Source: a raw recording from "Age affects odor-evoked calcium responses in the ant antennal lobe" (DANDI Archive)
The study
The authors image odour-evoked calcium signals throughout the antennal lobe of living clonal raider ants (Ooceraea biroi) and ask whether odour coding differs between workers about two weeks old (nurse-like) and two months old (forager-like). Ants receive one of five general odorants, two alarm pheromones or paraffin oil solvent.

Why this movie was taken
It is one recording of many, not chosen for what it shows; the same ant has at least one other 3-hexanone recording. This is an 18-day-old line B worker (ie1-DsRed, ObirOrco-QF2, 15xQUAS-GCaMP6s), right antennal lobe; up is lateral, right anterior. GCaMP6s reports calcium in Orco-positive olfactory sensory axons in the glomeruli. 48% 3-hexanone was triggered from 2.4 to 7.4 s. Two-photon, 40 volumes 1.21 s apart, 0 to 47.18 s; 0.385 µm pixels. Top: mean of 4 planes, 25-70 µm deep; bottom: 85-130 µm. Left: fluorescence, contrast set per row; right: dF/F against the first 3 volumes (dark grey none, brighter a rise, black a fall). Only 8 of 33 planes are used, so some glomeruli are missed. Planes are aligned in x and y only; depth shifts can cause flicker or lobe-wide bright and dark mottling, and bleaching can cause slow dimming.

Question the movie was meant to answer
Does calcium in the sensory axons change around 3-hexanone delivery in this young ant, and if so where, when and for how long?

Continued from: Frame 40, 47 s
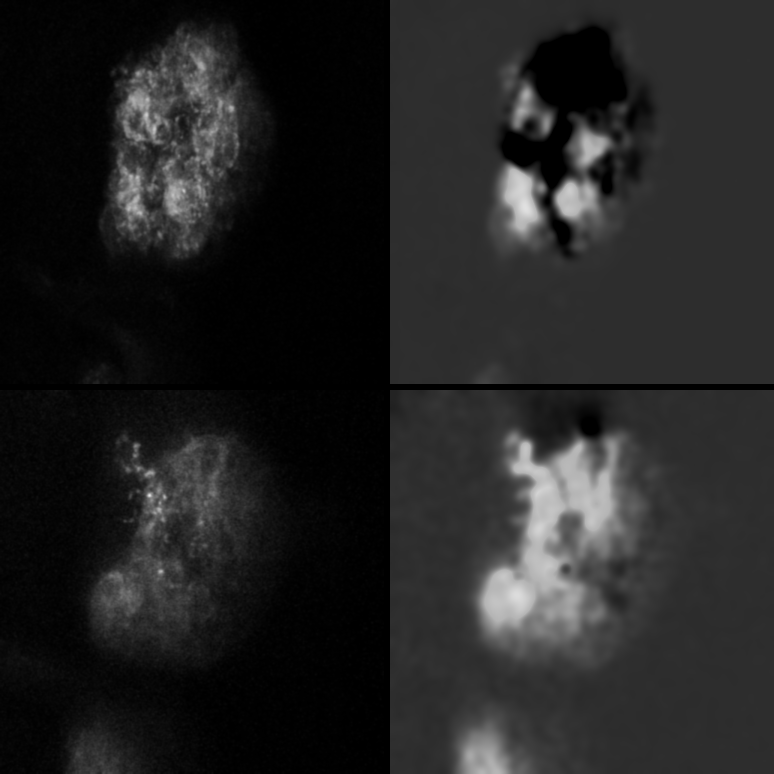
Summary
In this antennal lobe, Orco-positive sensory axons carry odour-driven spikes into glomeruli, where calcium entry triggers transmitter release and brightens GCaMP6s. The terminals were near baseline before delivery at 2.4 s. By 4.8 s calcium had risen about 60% across the deeper lobe. It climbed through and beyond valve closure at 7.4 s, peaked at about 13 s near 490% above rest (about 750% posteromedially), and then fell without a plateau, halving by about 29 s and ending near 80%. Shallower terminals joined more locally: a posteromedial cluster led, a posterolateral cluster strengthened steadily, and elevation covered most of that level by 15 s before becoming regional again by 21 s. Nothing clearly fell during the rise. Lateral shallow terminals dropped below baseline only after about 25 s, reaching about 50% down. From about 10 to 16 s new rings and branching points came into view and stayed, with a further small slip near 25 s, so lasting displacement mixes with the calcium signal.

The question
Yes for a response, partly for its details. Calcium rises around 3-hexanone delivery: flat before, present by 4.8 s, strongest posteromedially at both depths, peaking about 6 s after the valve command ended and declining without full recovery at 47 s. In this ant's second 3-hexanone recording the deeper lobe also rose by 4.8 s, favoured the posteromedial lobe and peaked near 430% at about 16 s, without the same branching points emerging. Propionic acid in the same ant gave only a slow fall of about 20%. Two other young ants given 3-hexanone also rose by 4.8 s. Movement, bleaching or a non-specific effect of odour delivery therefore cannot explain the main response. The lateral shallow loss, about 50% here but under 20% in this ant's other two recordings, is probably mostly displacement plus bleaching. True duration and individual glomeruli remain unresolved because of displacement and omitted planes. No solvent trial or older ant was examined, so an age effect cannot be judged.

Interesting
1. Axonal calcium kept rising for about 6 s after valve closure and then took some 16 s to halve. In *Camponotus* ants, projection-neuron signals return to baseline over several seconds after a 1 s odour pulse [PMC2841603], and in flies intense odour pulses give sustained receptor-neuron responses [PMC4994068]. Lingering odour or receptor afterdischarge could both apply. I am confident of the lag, which recurs in this ant's second recording, but not of its cause. A photoionisation detector beside antennal recordings would separate the two.

2. A rounded deep posteromedial core stayed strongest as its neighbours cleared. Until about 33 s it lost nearly the same fraction of its peak as the lateral band, so it mainly started higher; only later did it keep more, about 20% of peak at the end against 12 to 13% laterally and centrally and 5% anteromedially. I am confident that it persists, much less that it differs in kinetics. A concentration series with full-depth glomerular segmentation would test this.

3. Tissue medial to the lobe brightened and faded in parallel, peaking at the same 13 s, and also rose in the second 3-hexanone recording but not with propionic acid. It may be the left antennal lobe responding through the other antenna, but its identity is a guess. A wider scan would identify it, and covering the left antenna should then abolish its response.

